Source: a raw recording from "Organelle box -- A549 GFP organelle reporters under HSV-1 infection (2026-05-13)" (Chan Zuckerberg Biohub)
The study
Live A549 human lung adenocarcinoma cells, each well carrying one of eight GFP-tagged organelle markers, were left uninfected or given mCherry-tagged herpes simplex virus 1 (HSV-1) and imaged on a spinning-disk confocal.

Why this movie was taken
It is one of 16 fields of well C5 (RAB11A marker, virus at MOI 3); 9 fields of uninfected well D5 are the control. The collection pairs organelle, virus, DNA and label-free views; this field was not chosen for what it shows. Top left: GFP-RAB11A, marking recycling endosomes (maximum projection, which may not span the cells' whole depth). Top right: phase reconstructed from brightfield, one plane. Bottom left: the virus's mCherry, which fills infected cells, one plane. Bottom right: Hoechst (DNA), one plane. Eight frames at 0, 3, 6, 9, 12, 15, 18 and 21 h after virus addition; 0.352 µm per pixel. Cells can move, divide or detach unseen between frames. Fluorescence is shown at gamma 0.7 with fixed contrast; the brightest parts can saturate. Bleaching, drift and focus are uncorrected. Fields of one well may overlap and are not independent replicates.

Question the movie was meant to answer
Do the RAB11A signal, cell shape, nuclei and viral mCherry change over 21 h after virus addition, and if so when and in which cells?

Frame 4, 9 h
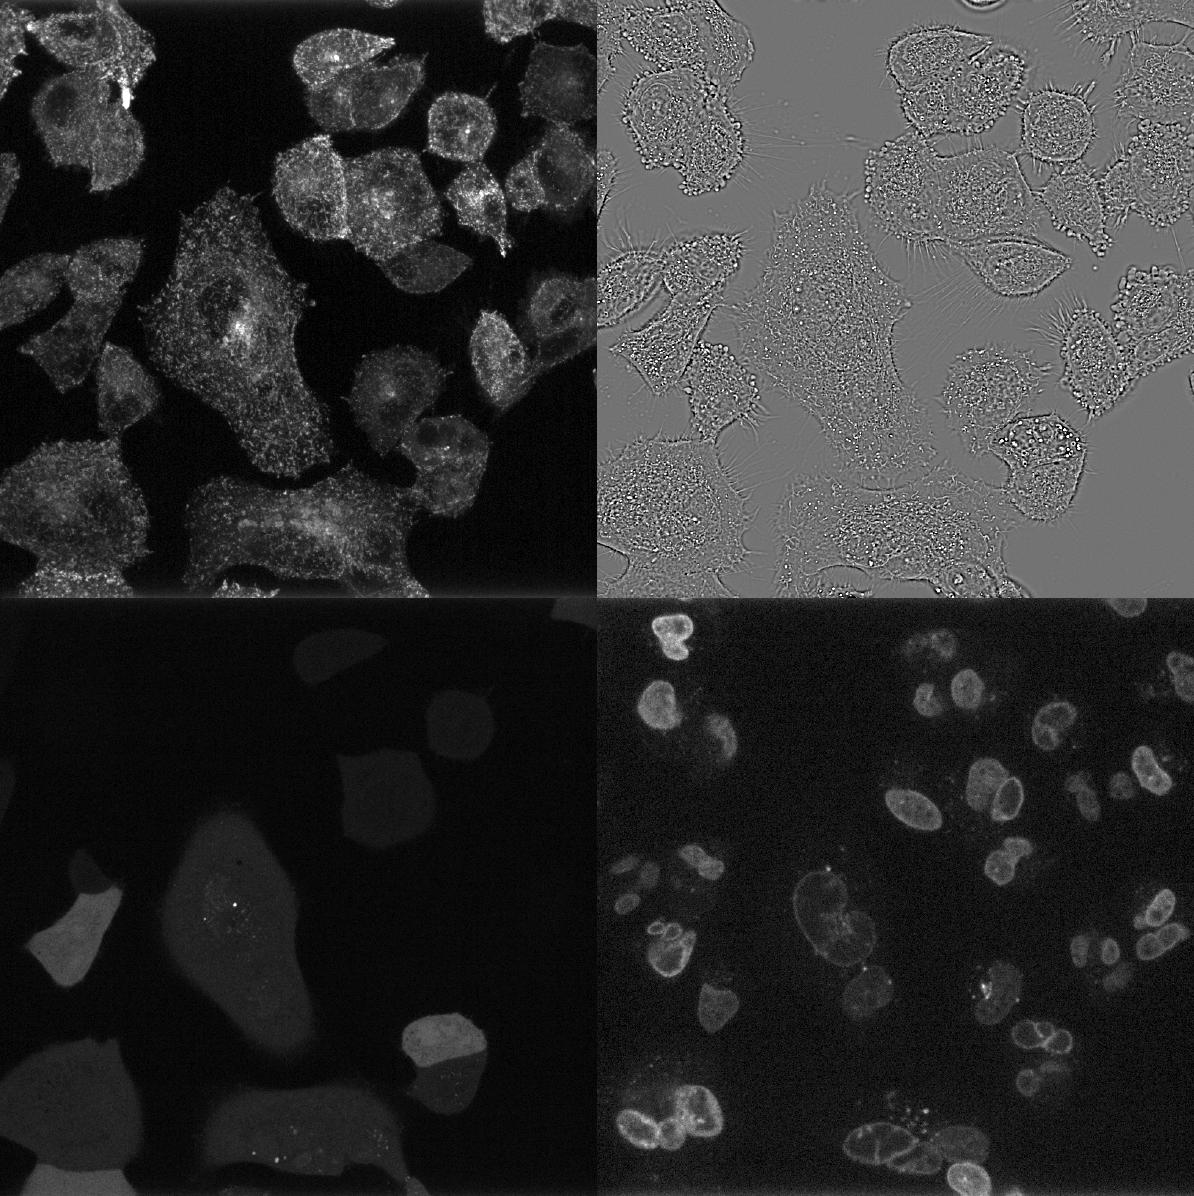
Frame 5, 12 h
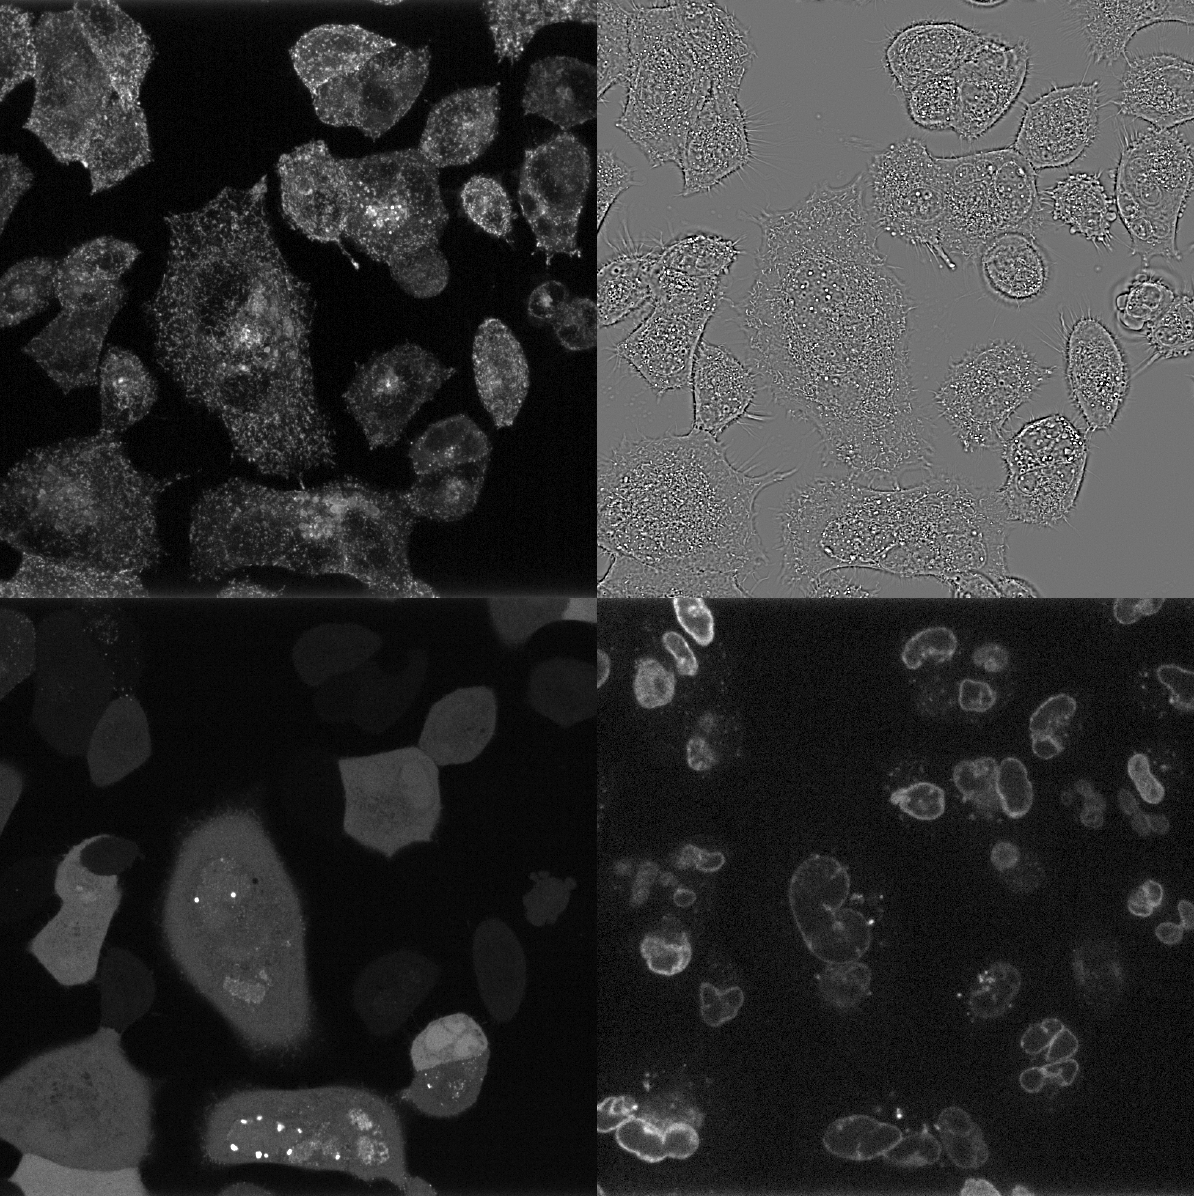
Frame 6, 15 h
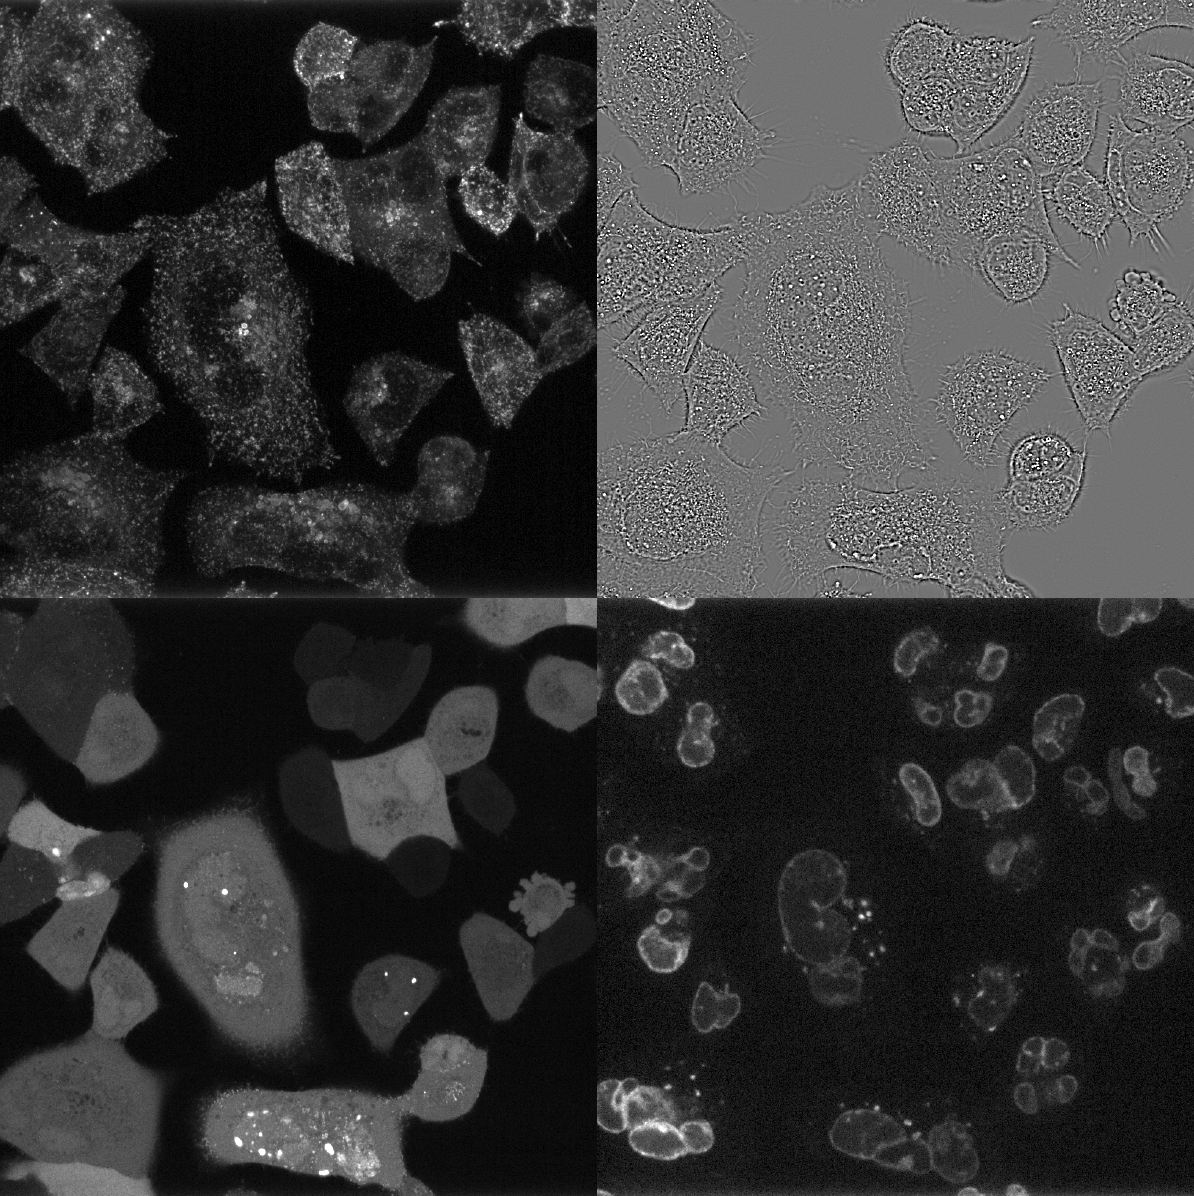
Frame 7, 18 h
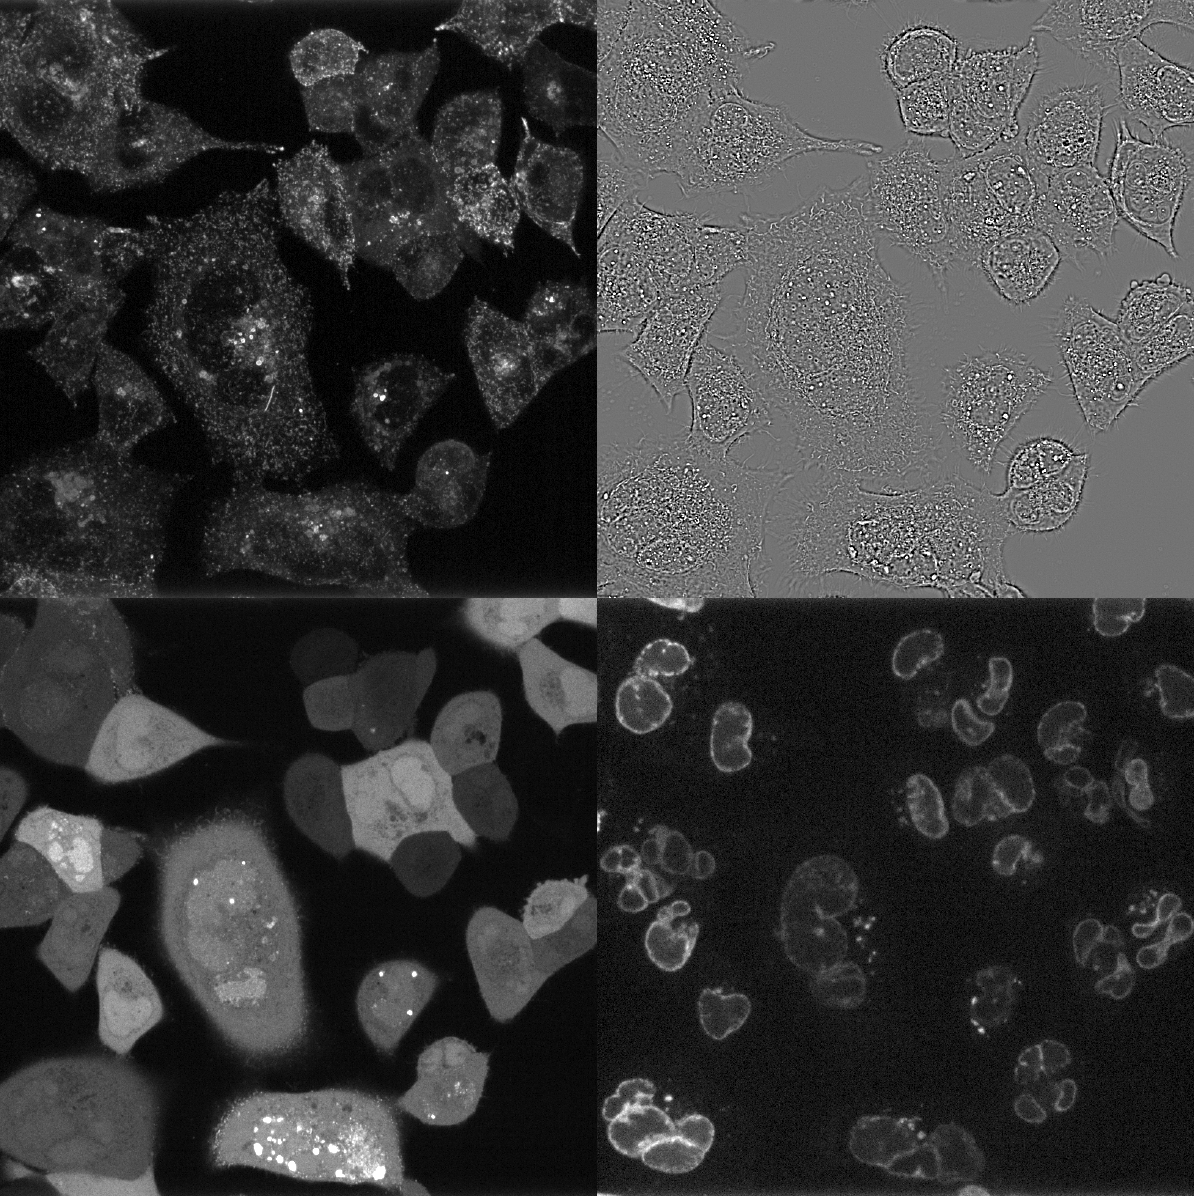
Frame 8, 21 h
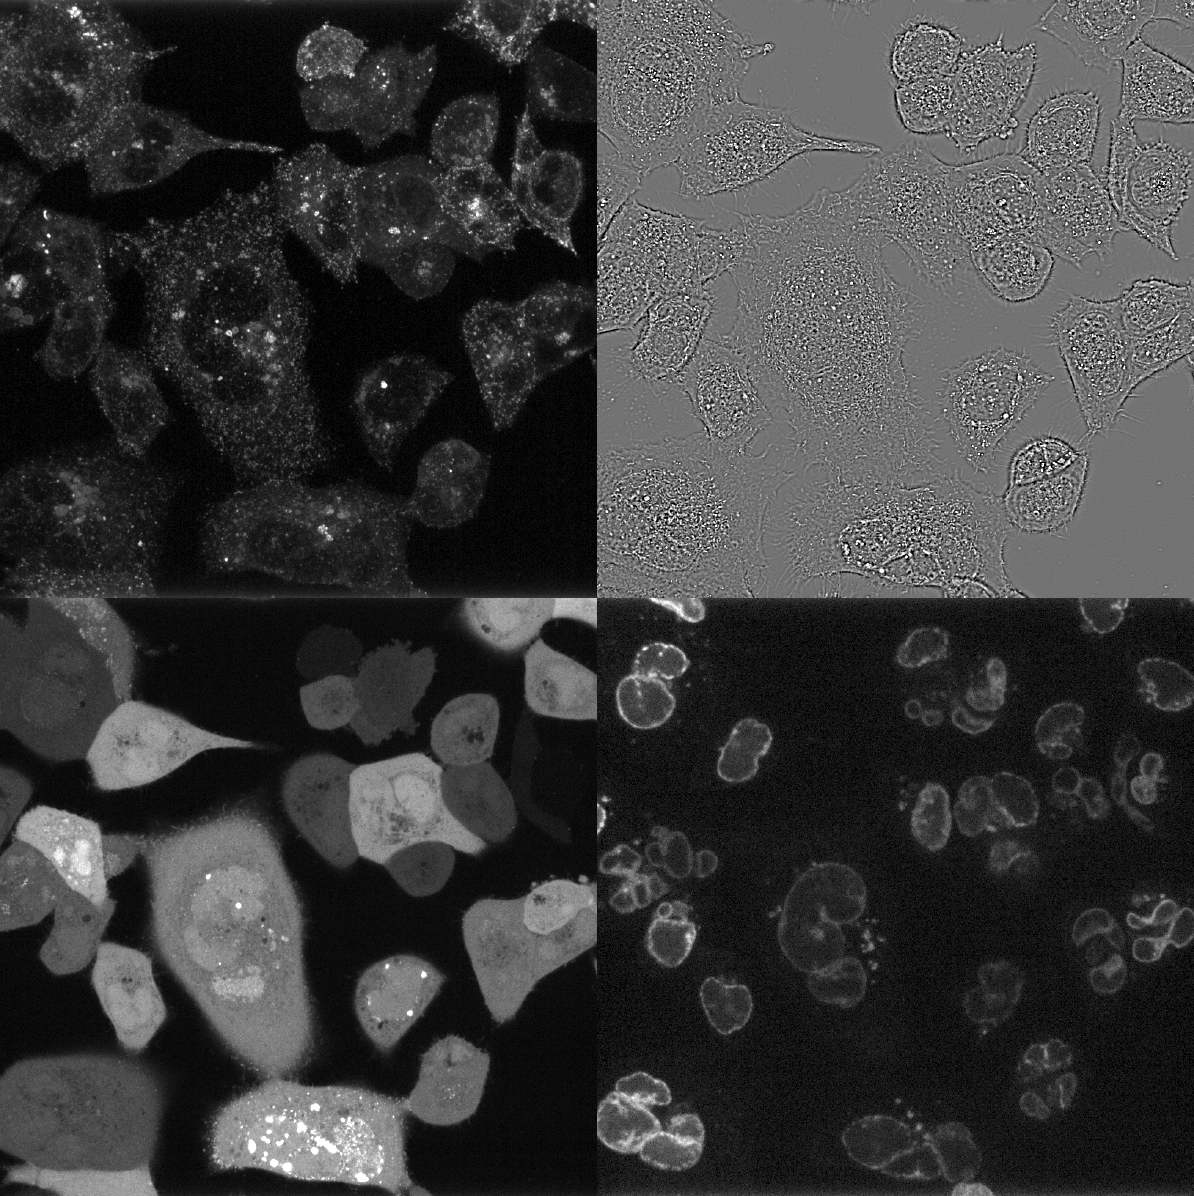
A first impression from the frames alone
Two persistent mCherry foci turn about each other at a nearly steady rate, possibly nuclear rotation or moving nuclear contents. Seen: from 12 to 21 h the two brightest foci keep a similar spacing that widens slightly, while the line joining them turns the same way in each interval. By eye on the close-up this is roughly 15-20 degrees per 3 h. The brighter focus and a weaker one at 9 h extend the trend if they are the same pair. The textured patch over the second nucleus barely moves, and the Hoechst specks by the cleft stay on the same side. In the neighbouring three-foci cell the foci show no comparable sustained turn. Known: microtubule motors can rotate interphase nuclei. Inference: either the folded nucleus rotates in shared cytoplasm while its partner does not, or replication/assembly bodies move inside a nuclear envelope that stays put. The earlier notes called the foci stable but did not report this motion. It rests on one cell, one plane and 3 h steps, so identity between frames is assumed.

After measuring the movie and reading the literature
A whole infected nucleus turns, carrying viral spots
In one large herpes-infected cell the main nucleus turned in one direction by roughly 50 degrees in nine hours, carrying two bright viral spots with it, but the cause is untested and nuclei in uninfected cells also appear to turn.

Limits first: this is one nucleus in one cell, DNA and mCherry are single planes 3 h apart, and the tests for cause (frequent 3D imaging, microtubule or dynein inhibition, many binucleate cells) cannot be run on these data.

A giant infected cell holds a large folded nucleus with two bright mCherry foci, one near the cleft and one at the nuclear edge, and a smaller nucleus pressed against it. The line joining the foci turns +17.8, +17.9, +18.0 and +15.7 degrees over the four intervals from 9 to 21 h.

Do the foci move within a still nucleus, or does the nucleus turn? The DNA channel answers this for 12-21 h. Relative to 12 h the Hoechst image has turned 17, 33 and 48 degrees, against 18, 36 and 52 for the foci, and the unrotated match is much poorer. The same code recovered known rotations. Turned back, the cleft, chromatin marks and foci superimpose. The inner focus stays within 1.5 px of its predicted place. The edge focus drifts up to 5 px, which growth or some sliding could explain. The cell's axis is stable to 18 h. The 9-12 h step is weaker: whole-nucleus masks failed or gave 10 degrees, and a later lobe mask gave 20-24. Wider masks also gave only 12 degrees for 18-21 h.

Could processing produce this? DNA and mCherry are not projections, and display saturation affects focus brightness more than position. A changed focal section or tilt could alter outlines, but is unlikely to turn several landmarks together.

The first reader thought the partner nucleus nearly still. Its best fit is a turn of about 12 degrees the other way in 2 of 3 intervals, in both channels, then none or a slight reversal. The gain in match is small, so reshaping remains possible. A second nucleus appears inside the outline between 6 and 9 h, which suggests fusion but may be overlap.

A viral effect is not shown. In two uninfected movies the median step is 9-13 degrees, registration error included, and 4 of 52 overlapping triples kept direction, against 0 of 10 tracked in infected movies, where the tracker missed this nucleus. A candidate repeat in another infected field was ambiguous.

The record reports no such analysis. The nearest result opened is a commentary on persistent nuclear rotation in human cytomegalovirus infection, driven through microtubules, dynein and LINC complexes; its primary papers were not open. What remains is one HSV-1 example of a known kind of motion, with a tentative opposite turn of the touching nucleus.

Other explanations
(1) Foci move inside a fixed envelope: about 4%. Against: cleft and chromatin turn too. Partial sliding of the edge focus (residual to 5.3 px, 1.9 um) is not excluded.
(2) Foci vanish and re-form, an accidental trend: about 2%. Against: near-equal steps and agreement with Hoechst. Needs minutes-scale imaging; cannot be run.
(3) Stage or cell rotation: about 1%. Against: stable cell axis to 18 h and no matching turn in the adjoining nucleus.
(4) Reshaping, tilt or a changed optical section imitating rotation: about 3%, higher for 9-12 h. Against: several landmarks keep their arrangement. Needs 3D DNA data; cannot be run, because Hoechst and mCherry are single planes.
(5) For counter-rotation: reshaping or section change of the small nucleus, about 40%; NCC gain over no rotation is only 0.02-0.1.
(6) Causes (microtubule motors, rolling contact, rearrangement after fusion) cannot be separated; no inhibitor or microtubule data here.

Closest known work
PMC8546703 (opened at the matching passages; a commentary, the nearest I could open): says Procter et al. 2018 saw persistent nuclear rotation in human cytomegalovirus-infected cells, not in uninfected cells, and that Procter et al. 2020 traced it to acetylated microtubules from the assembly compartment acting through LINC complexes and dynein. Same: sustained turning of a herpesvirus-infected nucleus. Differs: HSV-1, A549, one cell, 3 h steps, no perturbation, and turning also in uninfected cells. What is left as new: one HSV-1 example, and a tentative opposite turn of two touching nuclei.
PMC5896778 and PMC7644666 (the primary papers; not in the open collection): not read, so any HSV-1 comparison in them is unknown.
PMC2819424 (Levy and Holzbaur 2008, 'Dynein drives nuclear rotation during forward progression of motile fibroblasts'; not open; title): rotation without a virus.
PMC2882321 (abstract only): ICP0 dismantles microtubule networks in HSV-infected cells; relevant to the driver, untested here.
PMC8673650 (abstract only): HSV capsid motion relative to chromatin; abstract does not mention nuclear rotation.

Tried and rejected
Ellipse orientation of the folded nucleus: mask merged with the second nucleus. Circular masks for 9-12 h: false optima or 10 degrees; the lobe mask was chosen after seeing this. Automatic tracker: missed the folded nucleus and kept few infected pairs, so no infected-versus-uninfected test; its largest steps (70 degrees or more) are probably errors. Four-nucleus cell in field_C_5_8: hand outlines suggested a large turn, but correlation curves were too flat and changed sign. Onset was not measured: the cleft looks similar at 0-3 h by eye, and 6 h is at a different section. My first draft said that the other movies had been searched by eye for counter-rotating pairs; no systematic search was made, so that is withdrawn.

